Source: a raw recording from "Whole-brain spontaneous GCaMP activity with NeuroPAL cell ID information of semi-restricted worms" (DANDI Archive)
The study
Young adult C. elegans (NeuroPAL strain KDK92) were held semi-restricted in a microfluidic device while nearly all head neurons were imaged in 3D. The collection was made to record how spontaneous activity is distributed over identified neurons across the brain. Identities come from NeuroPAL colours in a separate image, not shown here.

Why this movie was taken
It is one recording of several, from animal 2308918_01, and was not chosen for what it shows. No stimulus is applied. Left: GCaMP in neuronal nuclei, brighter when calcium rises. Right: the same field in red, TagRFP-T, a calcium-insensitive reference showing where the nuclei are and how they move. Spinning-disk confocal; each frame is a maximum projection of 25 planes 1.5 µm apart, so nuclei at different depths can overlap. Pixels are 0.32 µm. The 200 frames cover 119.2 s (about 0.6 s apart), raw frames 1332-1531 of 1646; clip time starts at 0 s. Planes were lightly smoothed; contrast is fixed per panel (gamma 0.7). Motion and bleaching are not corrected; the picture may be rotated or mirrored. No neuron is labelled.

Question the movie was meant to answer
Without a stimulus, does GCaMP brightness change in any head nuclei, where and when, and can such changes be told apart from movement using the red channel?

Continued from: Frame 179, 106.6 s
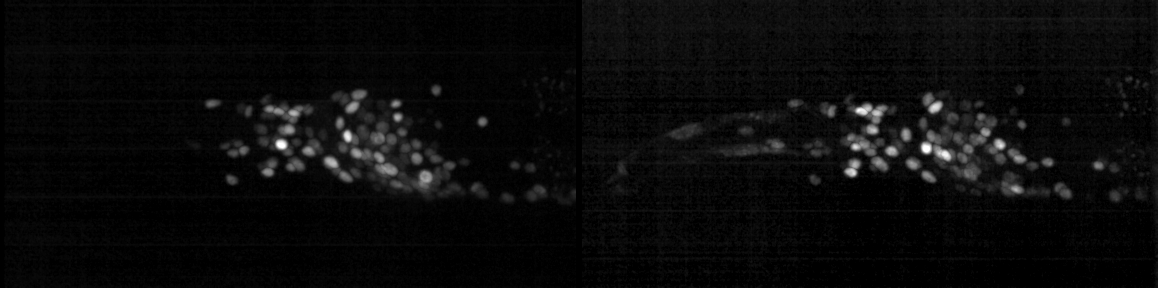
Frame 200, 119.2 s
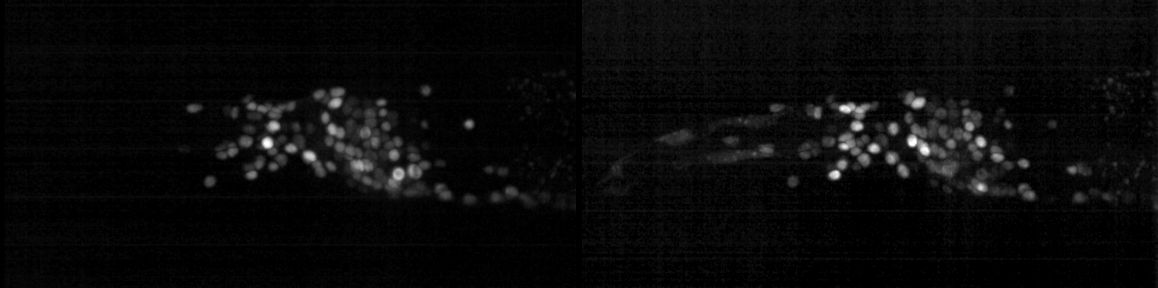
The worm keeps its nose bent ventrally while its trunk catches up with its head and its neurons settle into the new calcium pattern. The isolated dorsal nucleus slips back about 2 µm by 109.0 s, advances roughly 8 µm by 112.6 s, drifts back until 117.4 s and turns again. The ventral trail instead moves noseward by about 10 µm in all, mostly between 112.6 and 117.4 s, nearly twice the central ganglion's net gain. Trunk muscle probably pushes from behind, compressing the neck as ventral central nuclei become rounder and more upright. The earlier picture of a lagging, held trunk therefore describes only some phases.

In GCaMP, the ring-like nucleus brightens further by 109 s and stays high to the end at weak, steady TagRFP-T, and a second ring-like nucleus beside it rises from about 108 s. The ventral anterior nucleus stays bright. Both members of the central pair and the ventral-edge nucleus sink to a small fraction of their former GCaMP while TagRFP-T remains, so their calcium has probably fallen. The posterior dorsal nucleus fades by half under a persistent bend. Many neurons thus hold a redistributed pattern for more than ten seconds, which favours a lasting change of brain state over a movement effect.

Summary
A small set of head neurons around the nerve ring drives head and body-wall muscle, and the circuit keeps producing movement without a stimulus. Throughout, the worm shuttled its head back and forth within seconds, with an abrupt withdrawal of about 25 µm at 32.9-33.5 s, a retraction and return of nearly 20 µm at 78.5-82 s, and smaller reversals of direction near 51, 54, 57 and 59 s. It held its nose ventrally at about 23-31 s, 44-57 s, 69-79 s and from 93 s to the end. The ganglia sheared and stretched, and the ventral trail usually lagged until the trunk caught up at 112-117 s.

Two kinds of calcium change stand out. A posterior dorsal nucleus and a nucleus at the anterior edge of the central ganglion brightened together a few seconds into each of the four sustained ventral bends, peaking near 30, 52-55, 77-80 and 104 s, and faded after the first three ended. Then, from about 97 s, the wider pattern changed: the ventral-edge nucleus and central pair, bright until then, dimmed strongly, while a ventral anterior nucleus, the neighbour of the ventral-edge nucleus and later two ring-like rear ventral nuclei brightened. The new pattern lasted to the end.

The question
Yes, for a substantial number of nuclei. The posterior dorsal nucleus varied up to about fivefold in GCaMP relative to TagRFP-T, and the anterior-edge nucleus up to about fourfold, while TagRFP-T in each changed little. In the late change, 18 of 44 nuclei that could be followed reliably rose or fell more than 1.5-fold between about 92 and 116 s, against 4 in most earlier comparisons and 12 in the worst, so the change is broad. Opposite signs and steady TagRFP-T exclude displacement and bleaching as the cause. The red channel also removes false events: the ventral-edge nucleus brightened and dimmed with head movement at 51-59 s, but TagRFP-T did the same. Its initial rise over 0-6 s, its dip near 30 s and its late fall were not matched in TagRFP-T. Projected depths, some saturation in the brightest nuclei and missing identities still prevent a neuron-by-neuron answer.

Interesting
First, two nuclei repeated the same calcium cycle with four sustained ventral bends. They could be head-steering neurons; SMDV, RMDV and RIV are more active in ventral turns in freely moving worms [PMC13246447]. I am confident of the transients and moderately so of the link to bending, since four cycles are few and the posterior dorsal nucleus faded during the last bend. NeuroPAL identities, the full recording and silencing of SMD or RIV would test it.

Second, the late change moves many neurons in opposite directions. It could be a switch between antagonistic states, such as the anticorrelated AVA and RME groups reported elsewhere [PMC13661047]. I am confident that it happened and unsure which state it is. Tracking in 3D with identities would tell.

Third, nose bending and axial movement appear separable. Straightening preceded the push near 57 and 80 s, yet at 104-107 s the head advanced while still bent. Separate motor pools may control them; the behaviour is fairly certain, the mechanism is not. Posture tracking with selective silencing would test it.

